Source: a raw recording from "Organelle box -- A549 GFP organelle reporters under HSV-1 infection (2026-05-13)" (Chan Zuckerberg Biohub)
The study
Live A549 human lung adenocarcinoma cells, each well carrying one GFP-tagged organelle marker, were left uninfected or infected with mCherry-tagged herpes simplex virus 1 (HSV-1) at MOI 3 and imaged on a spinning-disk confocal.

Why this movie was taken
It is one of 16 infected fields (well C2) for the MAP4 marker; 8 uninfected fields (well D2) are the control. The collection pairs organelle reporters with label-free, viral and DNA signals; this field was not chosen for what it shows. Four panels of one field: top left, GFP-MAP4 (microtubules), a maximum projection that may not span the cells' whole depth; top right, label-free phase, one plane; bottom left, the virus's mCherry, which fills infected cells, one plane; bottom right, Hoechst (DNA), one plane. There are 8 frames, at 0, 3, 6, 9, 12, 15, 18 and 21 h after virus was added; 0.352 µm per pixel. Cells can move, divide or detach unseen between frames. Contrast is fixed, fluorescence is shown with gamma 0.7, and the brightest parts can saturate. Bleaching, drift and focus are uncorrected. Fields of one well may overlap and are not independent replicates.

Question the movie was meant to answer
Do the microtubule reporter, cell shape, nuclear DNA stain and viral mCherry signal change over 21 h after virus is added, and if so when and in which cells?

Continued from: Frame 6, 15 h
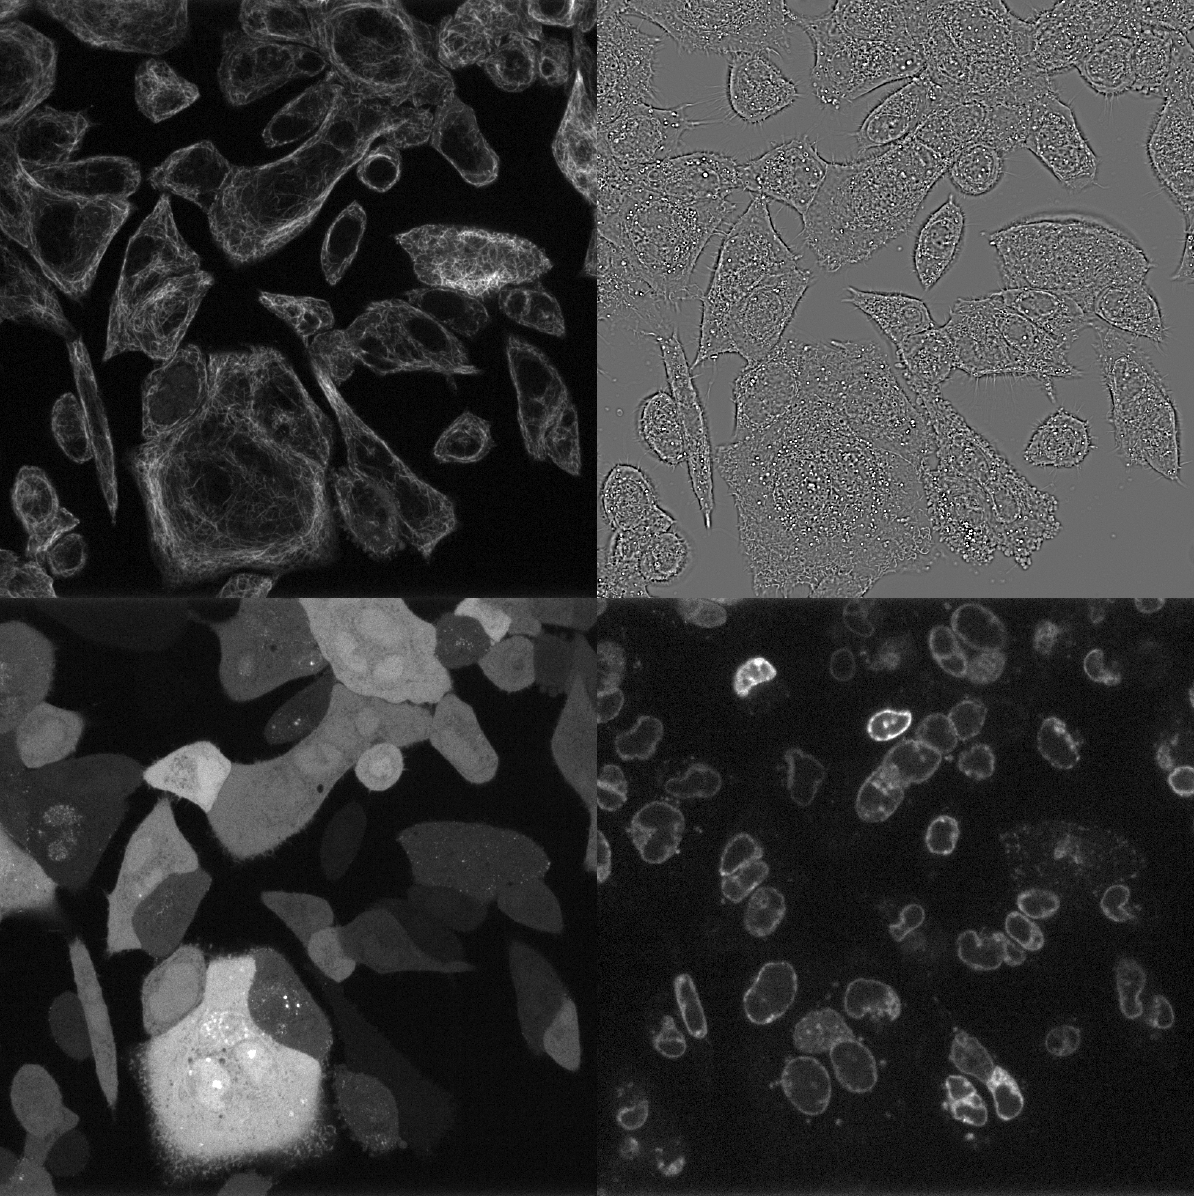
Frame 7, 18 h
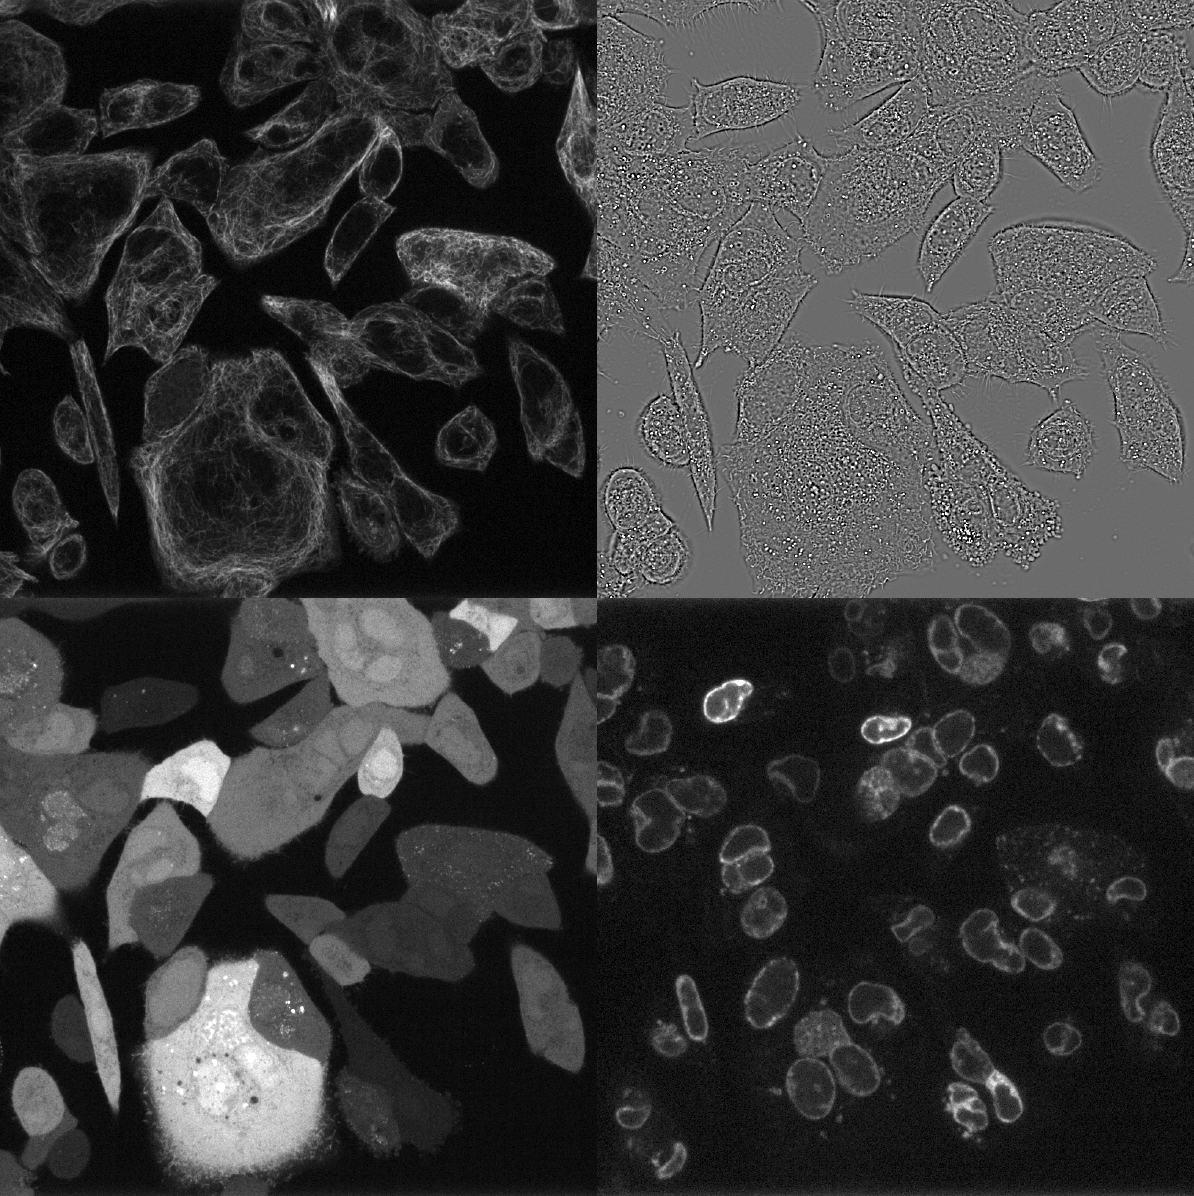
Viral protein keeps accumulating in lagging cells, and two neighbours have probably fused. Beside a cell whose single indented nucleus carries punctate mCherry in two Hoechst-poor lobes, the MAP4 seam has disappeared: both nuclei now lie side by side in one broad network, with the same mCherry level throughout. Their mCherry was already similar at 15 h. HSV-1 glycoproteins can fuse cells, though overlap remains possible. The nuclear mCherry fills regions that exclude Hoechst, as expected of viral replication compartments.

Two adjoining cells at the field's edge that differed sharply in mCherry at 15 h now look alike for another reason: the dimmer cell has more than doubled while the brighter one has not changed, and a MAP4 boundary still runs between them. Catching up explains this better than mixing, which should have dimmed the brighter cell. Sharp steps around the large cell persist.

The contracted cell has respread, and its bright nucleus now has a Hoechst rim as faint mCherry and a few puncta appear. It was therefore probably already infected at 15 h, so its contraction then cannot be taken as rounding without infection. The small round cell has also elongated while brightening, most strongly over its nucleus.

The large cell's mCherry rises further, but its peripheral MAP4 bundles persist: late expression still coexists with a filamentous array. Its hazy flanking neighbour keeps only marginal filaments.

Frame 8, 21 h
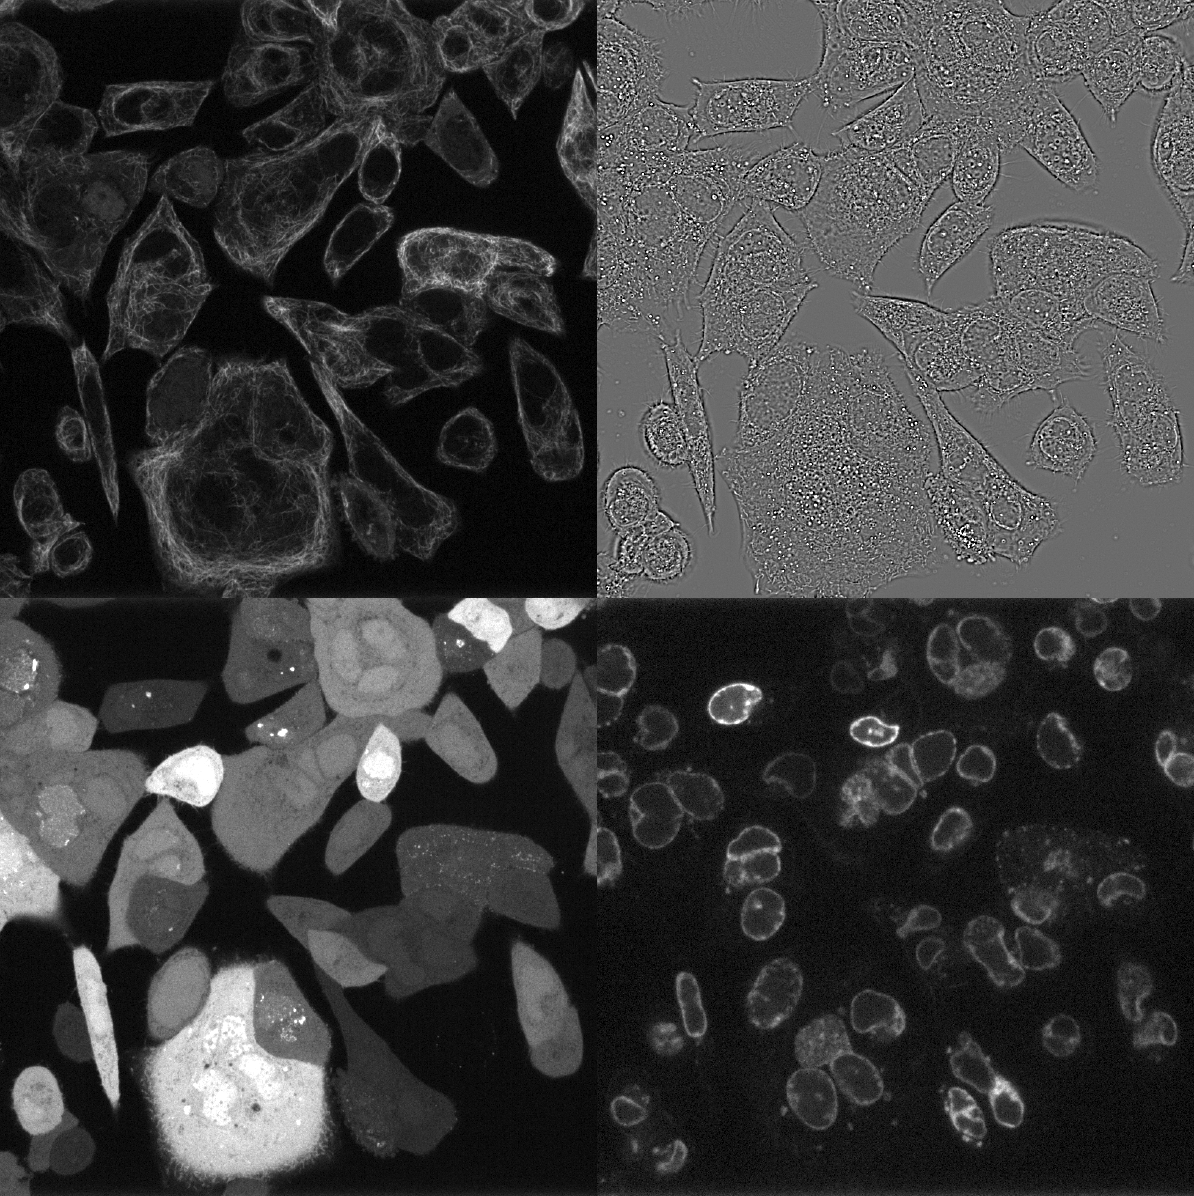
Late infection now pushes individual cells in different directions. The strongly positive cell beside the elongated cell contracts from an angular sheet into a teardrop, and its nuclear mCherry rises far above its cytoplasm; the small oval cell nearby also brightens over its nucleus. Nuclear build-up of viral protein is likely, though rounding adds thickness and the signal nears saturation.

Loss of ordered MAP4 reaches more cells. As the teardrop cell contracts, its filaments give way to a smooth haze, and the moderately positive cell that was already hazy loses most of its remaining filaments. In the probably fused cell, filaments also thin into haze and GFP fills one of its two nuclei while the other stays dark, so entry of MAP4 may depend on the state of each nucleus. Microtubule disassembly or MAP4 release could explain the haze. The large cell, among the brightest in mCherry, still keeps thick peripheral bundles around a sparse centre and dark nuclei, so the haze is not simply a product of viral signal. Its sharp mCherry steps again argue against fusion.

The two cells at the field's edge differ again: the one that was catching up has overtaken its neighbour, with a sharp step between them, so they had not fused. Elsewhere, puncta grow into larger clusters, probably viral assemblies. The weakly positive cell with the bright Hoechst rim spreads slightly further, and no widespread detachment is evident by 21 h.

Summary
A549 cells maintain shape and transport through microtubules, which MAP4 binds. HSV-1 is known from other work to use these tracks to reach the nucleus, where replication displaces host chromatin to the rim (PMC6832731). At 0–3 h the culture was cycling and spreading with essentially no mCherry. Viral expression appeared at 6 h, strongly in one large cell and faintly in several others, then spread from 9 h through most of the field by 12 h, probably reflecting differences in dose or entry timing. From 9 h, nuclei increasingly showed Hoechst rims around dim centres. Many cells contracted and gaps widened by 9–12 h; some later respread. Probable fusions formed a four-nucleus body by 9 h and joined two cells by 18 h; an apparent fusion at the field's edge was only one cell catching up. In the large cell, the fine MAP4 mesh became peripheral bundles by 12 h, which persisted to 21 h. From 15 h, other cells lost filaments to a MAP4 haze, sometimes inside the nucleus.

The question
Yes, all four readouts change, and the two uninfected fields examined do not change in the same way. mCherry is clear from 6 h, widespread but uneven at 12–21 h, and absent in controls. Nuclei with a Hoechst rim rise from about 12% at 3 h to 82% at 21 h by an automated estimate, against at most 17% in controls. Cell cover falls from about 91% to 82% while controls fill their gaps, and no mitosis was seen after 0 h although controls keep dividing. MAP4 signal per cell area falls by 46% from 3 to 21 h, against 14–22% in controls, so bleaching or focus alone is unlikely to explain it. Its pattern varies by cell: bundles in the large cell from 12 h, haze in a minority from 15 h, and filaments in most. Contraction can precede visible mCherry, and absence of mCherry does not exclude early infection.

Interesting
First, fusion is selective: some neighbours seem to merge, while the large cell keeps sharp steps with its flanking cells to 21 h. HSV-1 rarely fuses cells in other work (PMC5962101), so overlap must be excluded. Confidence is moderate. A membrane marker and frequent imaging would test this.

Second, several cells with weak diffuse mCherry carry bright puncta that grow by 21 h, so punctate and total signal are not simply proportional; other infected fields show this too. They could be assembly sites or endocytosed material. Capsid and lysosome staining, with a replication inhibitor, would separate these.

Third, MAP4 fate does not follow mCherry level. The large, bright cell keeps bundles and dark nuclei while dimmer cells become hazy, and within one probably fused cell GFP enters only one of two nuclei. Another infected field shows similar haze, whereas interphase nuclei in the controls stay dark. ICP0 can dismantle microtubules (PMC2882321), but MAP4 may instead detach from intact ones or a nuclear barrier may weaken. Confidence in the pattern is good, in the cause low. Tubulin co-imaging and a nuclear-envelope marker would test it.

